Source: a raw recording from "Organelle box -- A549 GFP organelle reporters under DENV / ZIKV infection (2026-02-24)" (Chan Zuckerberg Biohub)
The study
Live human A549 lung adenocarcinoma cells, each well carrying one GFP-tagged organelle marker, were imaged in 3D every 6 h on a spinning-disk confocal, in two uninfected wells, a dengue-virus well and a Zika-virus well.

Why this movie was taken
It is one field of many in a systematic collection of organelle reporters under infection, and was not chosen for what it shows. This field is from dengue well C4 (9 fields with this marker). Left panel: GFP-tagged ATG101, a marker for autophagosome formation sites, as a maximum projection that may not span the cells' whole depth (gamma 0.7; the brightest parts can saturate). Right panel: label-free phase of the same field, one plane. There are only 4 frames, at 0, 6, 12 and 18 h after the first; filming began a few hours after virus was added, exact delay and dose not given. Scale 0.352 µm per pixel, so each panel is about 210 µm wide. No channel reports which cells are infected. Cells can move, divide or detach unseen between frames. Contrast is fixed across the listed movies; bleaching, drift and focus are uncorrected. Fields of one well may overlap and are not independent replicates.

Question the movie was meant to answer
Do the distribution and brightness of GFP-ATG101, and the cells' appearance in phase, change over 18 h in a dengue-exposed well, and does any change differ from that in uninfected or Zika wells?

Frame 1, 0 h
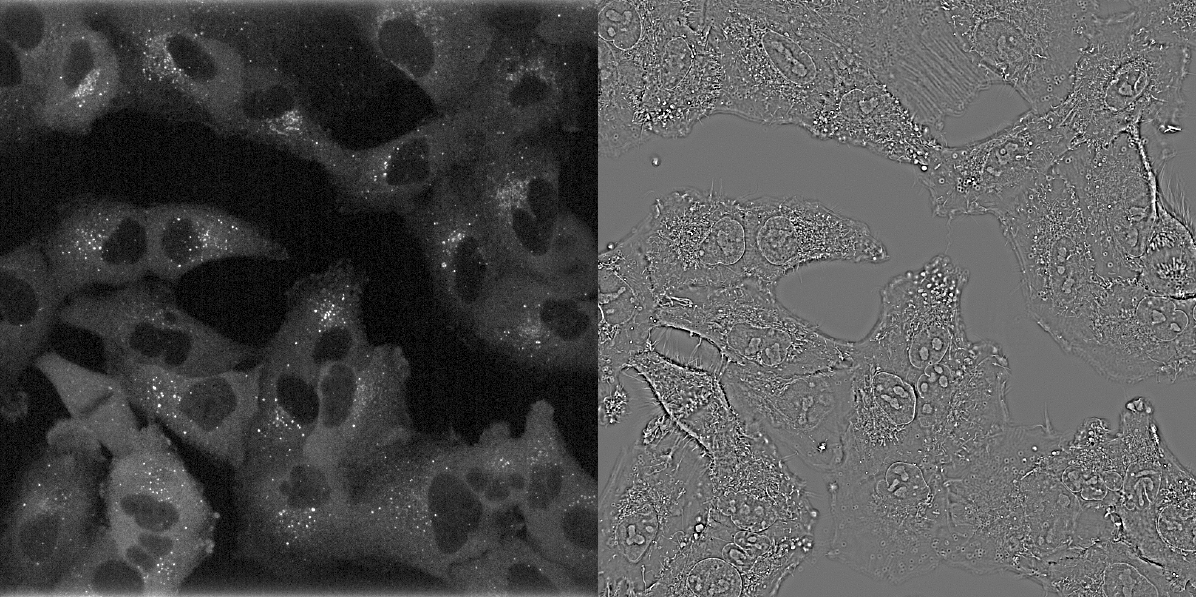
These A549 cells carry GFP-tagged ATG101, which pairs with ATG13 in the ULK1 kinase complex, along with ULK1 and FIP200. In other work, most of this complex is dispersed in the cytosol; when mTORC1 inhibition or other stress triggers autophagy, it gathers briefly on ER-associated membrane, where the phagophore forms. Dengue replicates on remodelled ER and is known to engage autophagy, including lipid-droplet breakdown (PMC3185800), so the experiment asks whether infection alters where this machinery assembles.

At this first time point interphase cells hold two pools of ATG101. A diffuse pool fills the cytoplasm and is weaker in nuclei, while puncta gather mostly beside the nucleus, as in the cell at the centre with a cluster between its nucleus and its leading tip. Neighbours differ widely in both pools, which could reflect reporter level, cell thickness or autophagic activity. The puncta are probably initiation sites in part, but one still image cannot distinguish these from longer-lived aggregates or autofluorescent lysosomes.

One cell in the lower-left group is in mitosis, probably metaphase: it has drawn in, leaving retraction fibres along its edges, it shows no nucleus, and a narrow bar excluding ATG101 is probably the chromosome plate seen edge-on. Diffuse ATG101 fills this thickened cell brightly and its few puncta are faint and scattered. The other cells are mostly flat and attached, with clear nucleoli and open gaps between groups; some contain round vesicles or several nuclear profiles. Widespread rounding is absent, but that does not show who is infected: a few hours after exposure, infected cells would probably still look normal.

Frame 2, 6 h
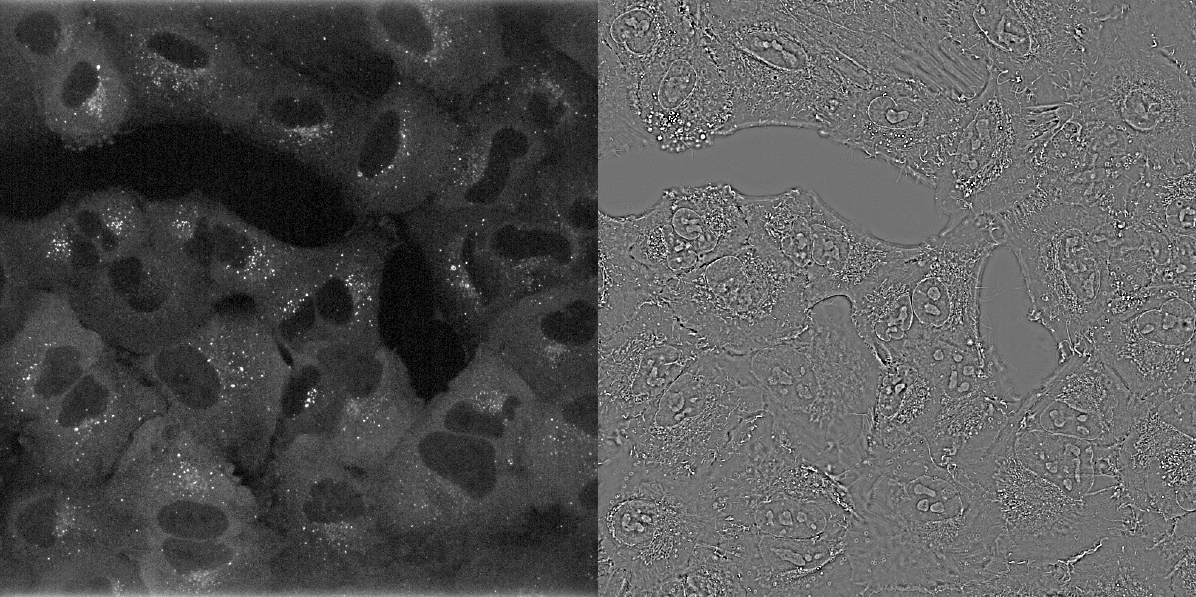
The cells have mainly spread and moved together over these 6 h, while ATG101 keeps the same two-pool arrangement. The cell-free area has fallen by about half, leaving one channel and a narrow slit, with thin, flat cytoplasm now reaching from neighbour to neighbour. Migration and spreading probably did most of this. Division added at least one cell: where the metaphase cell stood, two similar nuclei now lie side by side, probably its daughters. They have flattened, their diffuse ATG101 is dimmer than in the mitotic cell, and bright puncta have gathered beside each nucleus, so the perinuclear clustering seems to re-form with interphase.

ATG101 puncta elsewhere still cluster beside nuclei, tightly in some cells and loosely scattered in others, with no field-wide rise. Individual ATG13 initiation sites last about 3 min in other work (PMC7138195), so any seen now must be new assemblies; a similar pattern 6 h later could mean steady turnover in the same region, or durable aggregates or lysosomes. The brightest diffuse cell low in the field also looks dimmer, probably because flattening thins the cytoplasm, though bleaching or cell exchange would also fit; the typical cell's diffuse signal is unchanged.

Phase shows flat, attached cells without widespread rounding, so no dengue-specific damage or autophagic response is evident yet.

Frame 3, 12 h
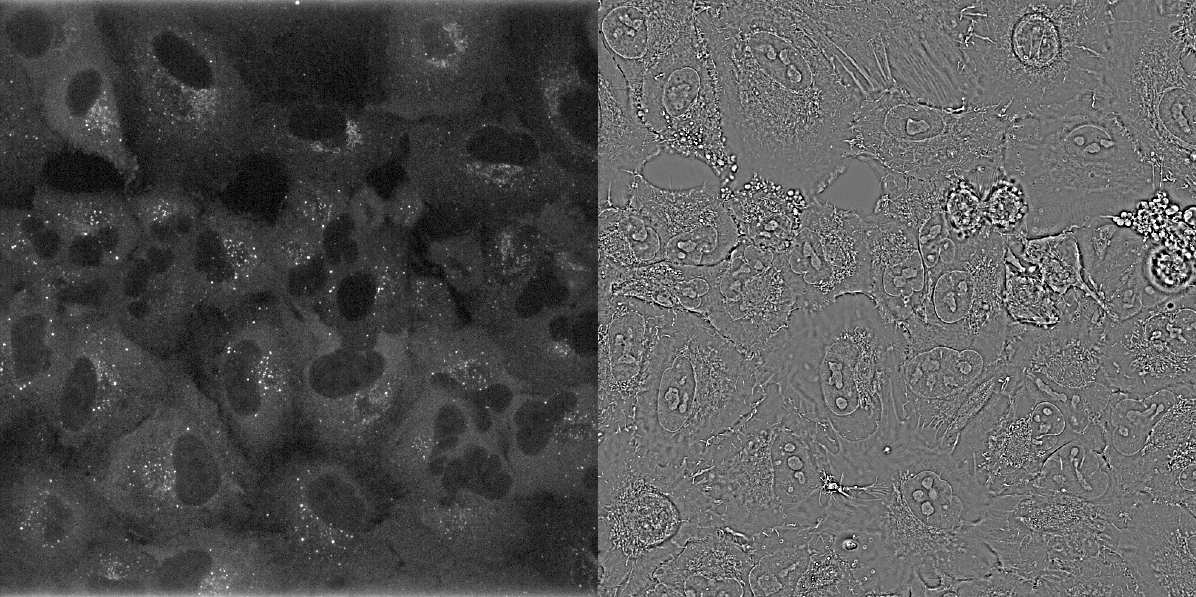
The cell layer continues to close, leaving only a few small pockets of the former channel, but some cells now break from the flat, attached state. In phase, a cluster of blebs sits against a rounded cell at the field's right edge, probably a dying cell and perhaps an apoptotic one. Dengue could cause such death, but crowding, imaging stress or ordinary turnover could too; infection is unmarked, and similar blebbed bodies occur in uninfected wells.

Other rounding is probably division. Two touching, equal-sized round cells beside the remaining gap, joined at a cleft, still contain diffuse ATG101, and in one a dark central bar is probably condensed chromatin; they are most likely daughters at the end of mitosis, though the earlier stages fell between frames and a dying pair is not excluded. A compact, angular cell nearby keeps a nucleus and cytoplasmic ATG101, so it may only have contracted or not yet spread; death is not shown.

ATG101 puncta still gather beside nuclei in flat cells, without a field-wide rise, and the rounded cells show no striking accumulation, although their tops may lie outside the projection. The typical diffuse signal is unchanged. Only the brightest cytoplasm is lower than at the start, which makes cells look more even, as expected when the thickest cells flatten, though bleaching could contribute.

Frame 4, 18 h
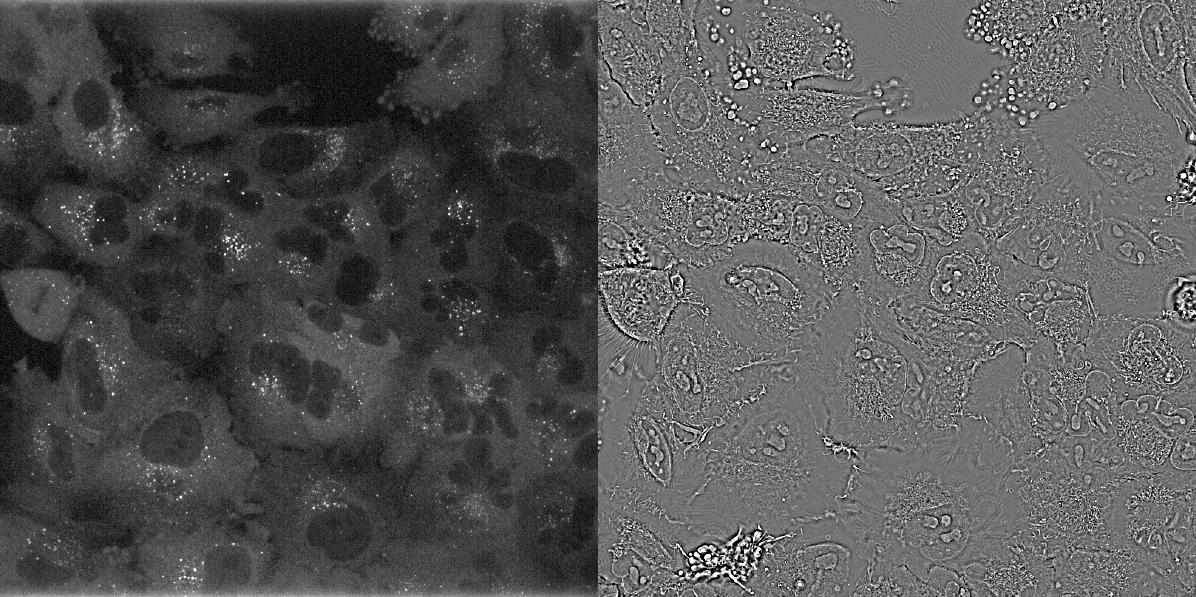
The layer both loses and renews cells over this interval. The earlier pockets have closed, but a new gap has opened at the top where a thin, flat cell lay at 12 h. Round blebs or vesicles line the bordering cells' edges, suggesting retraction or detachment, and a shrunken, blebbed body low in the field is probably a dying cell. Dengue could contribute, but infection remains unmarked. Where the touching round pair and the angular cell stood, flat cells with lobed nuclei now lie and no remains are left, which fits re-spreading after division better than death, although cell exchange is possible.

At the left edge, a second cell is in mitosis, probably metaphase: it has rounded up on retraction fibres, opening a small gap beside it, and a narrow bar excluding ATG101 is probably the chromosome plate. As in the metaphase cell at 0 h, diffuse ATG101 fills it, looking brighter probably because the cell is thicker, and its puncta are scattered, so clustering probably depends on interphase organisation around the nucleus. Live imaging of ATG13 elsewhere found initiation repressed in mitosis (PMC7138195), although another study reports that mitotic phosphorylation of ULK1 and ATG13 promotes autophagy (PMC7282624); some puncta may be durable structures.

Several interphase cells show tight, bright perinuclear clusters, but others do not, and puncta over the whole field are no more numerous than at earlier times. This is a difference between cells rather than a field-wide response; focus could contribute.

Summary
ATG101 works with ULK1, ATG13 and FIP200 to start autophagosomes. In other work, most of this complex is cytosolic until stress gathers it on ER-associated membrane. In these A549 cells, diffuse ATG101 fills the cytoplasm and is weaker in nuclei, while puncta lie mostly beside nuclei. Both pools persist at all four times. Some puncta are probably initiation sites, but 6 h gaps cannot separate repeated assembly from durable aggregates or lysosomes.

Cells spread and moved together between 0 and 6 h, halving the open space, and by 12 h only small pockets remained. Cells also divided: a probable metaphase cell at 0 h was replaced by two likely daughters at 6 h, a round touching pair at 12 h is probably another division, and a second metaphase cell stood at the left edge at 18 h. Typical diffuse ATG101 stayed level; only the brightest cytoplasm dimmed, probably through flattening or bleaching. Probable dying cells, blebbed and shrunken, appeared at 12 and 18 h, and at 18 h a gap had opened at the top between bleb-lined cells.

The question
Partly, and with no sign of a dengue-specific change. ATG101 keeps its two-pool distribution from 0 to 18 h. Median diffuse signal is nearly constant (109 to 115 arbitrary units), and puncta fall slightly, from 143 to 121 per 10,000 µm² of cell-covered area. One other dengue field (175 to 135) and three uninfected fields (174 to 139, 175 to 125, 167 to 121) fall similarly, while one Zika field stays level (182 to 178). The brightest cytoplasm dims in all six fields. Tight clusters in some cells at 18 h therefore do not amount to a field-wide rise. In phase the layer closes by 12 h, then probable death and a new gap appear, but closure, blebbed bodies and bleb-lined edges also occur in uninfected wells. The Zika difference is one field and cannot be assigned to infection. Crowding differs between fields, infection is unmarked, and bleaching and focus are uncorrected, so a modest effect or one confined to few cells could be missed. Unchanged ATG101 does not exclude altered autophagic flux.

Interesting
1. Many cells contain several or lobed nuclear profiles, already at 0 h and prominently at 12 and 18 h; at 18 h some puncta clusters sit among the lobes. Uninfected wells show them too, so virus-induced fusion is not needed; failed cytokinesis or abnormal mitosis is likelier, and the clusters may mark a centrosomal region. I am confident of the profiles, not their cause. Test with DNA and membrane stains, frequent imaging, and pericentrin labelling with nocodazole.

2. Round blebs or vesicles line some cell edges facing open space, at 0 h as well as 18 h. Those beside the new gap contain faint diffuse ATG101, suggesting cytoplasm-filled blebs. Heavily bleb-lined cells also border open space in uninfected wells, so infection is not required. Good confidence in that, low in the cause; test with annexin V, a membrane dye and ROCK or caspase inhibition, in infected and control wells.

3. Both probable metaphase cells keep only scattered ATG101 puncta, as do dividing cells in an uninfected well, and the likely daughters at 6 h have clusters beside their nuclei again. Clustering may therefore dissolve and re-form with each division. The remaining puncta could be durable structures or continuing initiation, and published work disagrees on mitotic autophagy (PMC7138195, PMC7282624). Few cells, so confidence is low to moderate; test with minute-scale imaging, FIP200 and LAMP1 co-labelling, and ULK1 inhibition.

